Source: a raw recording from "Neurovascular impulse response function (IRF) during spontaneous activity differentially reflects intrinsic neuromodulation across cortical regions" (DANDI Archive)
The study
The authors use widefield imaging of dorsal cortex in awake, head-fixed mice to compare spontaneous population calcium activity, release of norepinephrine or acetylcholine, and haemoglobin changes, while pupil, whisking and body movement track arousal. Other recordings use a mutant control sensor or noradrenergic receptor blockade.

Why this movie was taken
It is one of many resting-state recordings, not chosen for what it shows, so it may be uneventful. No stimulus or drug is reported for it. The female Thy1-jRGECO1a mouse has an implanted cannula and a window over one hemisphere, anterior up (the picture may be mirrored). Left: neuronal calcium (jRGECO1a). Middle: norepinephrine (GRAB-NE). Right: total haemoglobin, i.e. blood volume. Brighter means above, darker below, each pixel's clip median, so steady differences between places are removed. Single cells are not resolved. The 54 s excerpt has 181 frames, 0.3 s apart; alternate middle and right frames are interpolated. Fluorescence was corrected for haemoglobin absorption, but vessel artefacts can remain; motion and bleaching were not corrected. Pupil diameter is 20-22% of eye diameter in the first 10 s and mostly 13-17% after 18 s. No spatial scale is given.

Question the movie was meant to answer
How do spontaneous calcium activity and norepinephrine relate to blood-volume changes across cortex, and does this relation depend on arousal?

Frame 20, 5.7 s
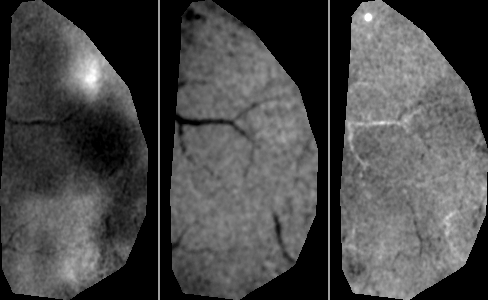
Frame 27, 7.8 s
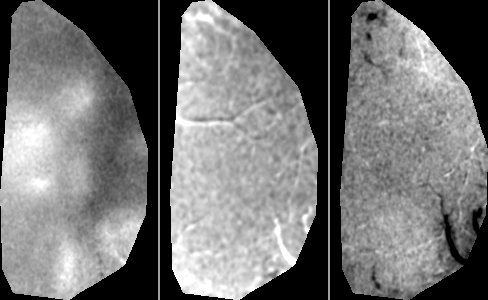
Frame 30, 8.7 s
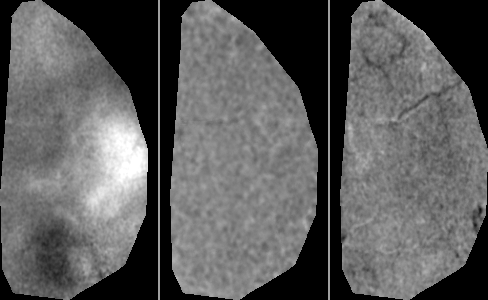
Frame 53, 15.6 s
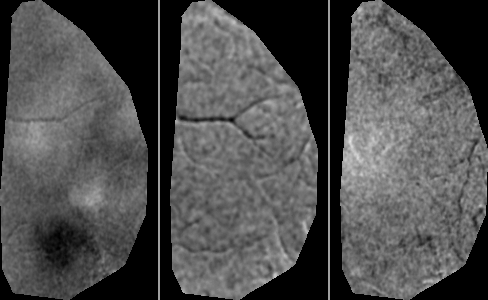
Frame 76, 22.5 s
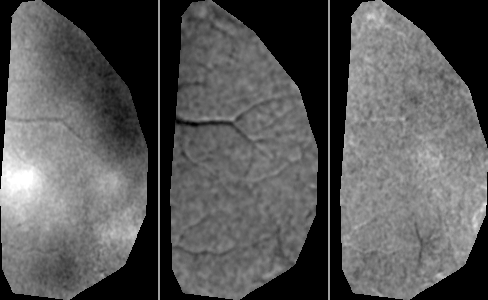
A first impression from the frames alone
Posterior and lateral excitatory populations take turns: one is often silent while the other fires. Seen: posterior cortex is deeply quiet while lateral or central-lateral neurons fire at 8.7, 10.8, 12.3, 19.8, 26.1, 36.9, 45.0, 51.9 and 54.0 s. The reverse (posterior active, lateral or central-lateral quiet) appears at 1.5, 5.7, 15.3, 29.4, 38.4 and 47.7 s. The notes describe these as separate episodes and do not identify a recurring opposition. No hemisphere mean was removed from calcium, so global-signal removal did not create it. Inference: whisking or touch may recruit barrel cortex while cross-modal inhibition or withdrawn thalamic drive suppresses visual cortex, or slow up/down states may alternate between areas. Exceptions occur: at 4.5 and 27.6 s lateral cortex is active with some posterior activity, and at 30.6 s the pattern is weak.

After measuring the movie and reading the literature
Visual and whisker cortex seldom truly alternate
In one 54-second clip from an awake mouse, the back (probably visual) and side (probably whisker) cortex were nearly independent, with only a slight tendency to be opposite, and in none of four other calcium clips was that tendency seen.

Opposition between posterior and lateral cortex appears in one of five calcium clips, weakly. Atlas alignment, full 10 Hz sessions, sub-second whisking and silencing could not be tested, so areas and mechanism are unproven.

The events are real. Posterior, probably visual, cortex drops into dark discs, and lateral, probably barrel, cortex brightens by 4% or more. These are regional calcium changes, not vessel shapes.

They mostly do not take turns. The two traces have r -0.12, at the edge of chance, with a sign that depends on where regions are drawn. When posterior cortex is quietest, lateral cortex is not raised. Several listed examples fail on measurement: lateral cortex is low or neutral at 45.0 and 51.9 s, and posterior cortex is barely up at 5.7 and 47.7 s and not up at 29.4 s.

A residue speaks against pure independence. Fifty-nine frames meet the reader's either/or rule against about 46 expected; a single fixed pair shows a surplus too, 44 against 33. Against unrelated movies these give p 0.05 and 0.09. The effect lies at 0.4-0.8 Hz (r -0.29 and -0.36, family-wise p 0.024), and r in 18 s windows never rises above zero. But strong events show no surplus, the last third of the clip almost none, and slower rhythms none. Regressing out the other two channels reduces r to -0.05, and adding a vessel proxy to about zero, though that may also remove neural signal. Sampling every third frame could have aliased faster rhythms; the 54 s excerpt itself may be unrepresentative.

It does not repeat: 0 of 4 other calcium movies, two from this mouse. All six windows correlate positively overall, and opposed frames are rarer than chance. The same count correctly finds co-activation in control pairs.

The proposed cause is not supported. In 2 s bins lateral calcium does not follow whisking or movement, while posterior calcium tends to rise with both, the reverse of whisking suppressing visual cortex.

Best account, about 65%: largely independent regional fluctuations over a shared signal that is weaker here (39% of pixel variance against 47-71% elsewhere). A real weak antiphase, about 20%, and a contamination or aliasing residue, about 10%, remain.

The record describes arousal and connectivity, not this opposition; the paper was not found. The nearest paper opened, PMC5883328, shows that arousal modulates visual and barrel cortex differently, without alternation in the passages read. Recurring turn-taking should be dropped; at most a weak single-clip antiphase is left to check.

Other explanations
1) Real but weak antiphase at 0.4-0.8 Hz in this state. For: family-wise p 0.024, mismatched-movie p 0.03/0.007. Against: 1 of 5 clips, nearly absent in the last third, falls to -0.11/-0.15 after GRAB and haemoglobin regression (this could also remove real neural signal, and those channels are interpolated). About 20%.
2) Residual haemoglobin/motion contamination, or aliasing, adds the small negative correlation. For: regression reduces it to zero, and the vessel-contrast proxy correlates with lateral calcium (0.19, 0.30). Every third frame of 10 Hz was kept, with no temporal filter described, so faster rhythms could fold into 0.4-0.8 Hz (inference, untestable here). Against: the broad regional discs do not follow vessels. About 10%, for the residue only, not for the events.
3) Whisking or movement drives barrel and suppresses visual cortex. Against: lateral r 0.06 with whisking and -0.04 with movement; posterior +0.33 and +0.34 (27 bins of 2 s, not tested for significance). Sub-second effects untested. About 3%.
4) Slow up/down alternation. Against: no opposition below 0.4 Hz; posterior lows under -1.5% last 3 frames at most. About 2%.
Global-mean removal: none is described for calcium.

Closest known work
Nearest opened: PMC5883328 (passages read). Widefield voltage imaging in mice: arousal depolarises then hyperpolarises V1 but only hyperpolarises barrel cortex. Same: the two areas differ in spontaneous, arousal-linked modulation. Differs: voltage, locomotion/pupil filters, no alternation between the areas.
PMC6510533 (passages read): ongoing activity is largely bilateral with area-specific seed maps. Differs: homotopic coupling; no visual-barrel opposition in the passages read.
PMC7026117 (passages read): spontaneous regional depolarisations (motifs) in limb and barrel cortex; its reference list includes Mohajerani 2013, 'Spontaneous cortical activity alternates between motifs defined by regional axonal projections' (title only, not opened), a lead to alternating motifs. Differs: no visual-barrel antiphase in the passages read.
PMC4923135 (abstract only): global signal regression may introduce spurious negative correlations, in human fMRI.
Left as new: at most a weak 0.4-0.8 Hz visual-barrel opposition in one clip.

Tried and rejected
Global-signal regression gives r -0.42/-0.46 here; removing the rest of cortex makes posterior-lateral negative in all six other windows too (-0.13 to -0.33; central-lateral -0.26 to +0.06), so it is not evidence of antagonism. Lagged correlation only +0.17 (lateral) and +0.23 (central-lateral) at 0.9 s. Thirds, raw lateral r -0.06, -0.28, -0.03. Coherence at the posterior peak (0.16 Hz) 0.06. Alternate-frame subsets keep r at -0.10 to -0.14, so one odd frame does not make it. I had first blamed the reader's flexible either/or rule for the surplus; the fixed-pair counts show the rule is not the whole reason.

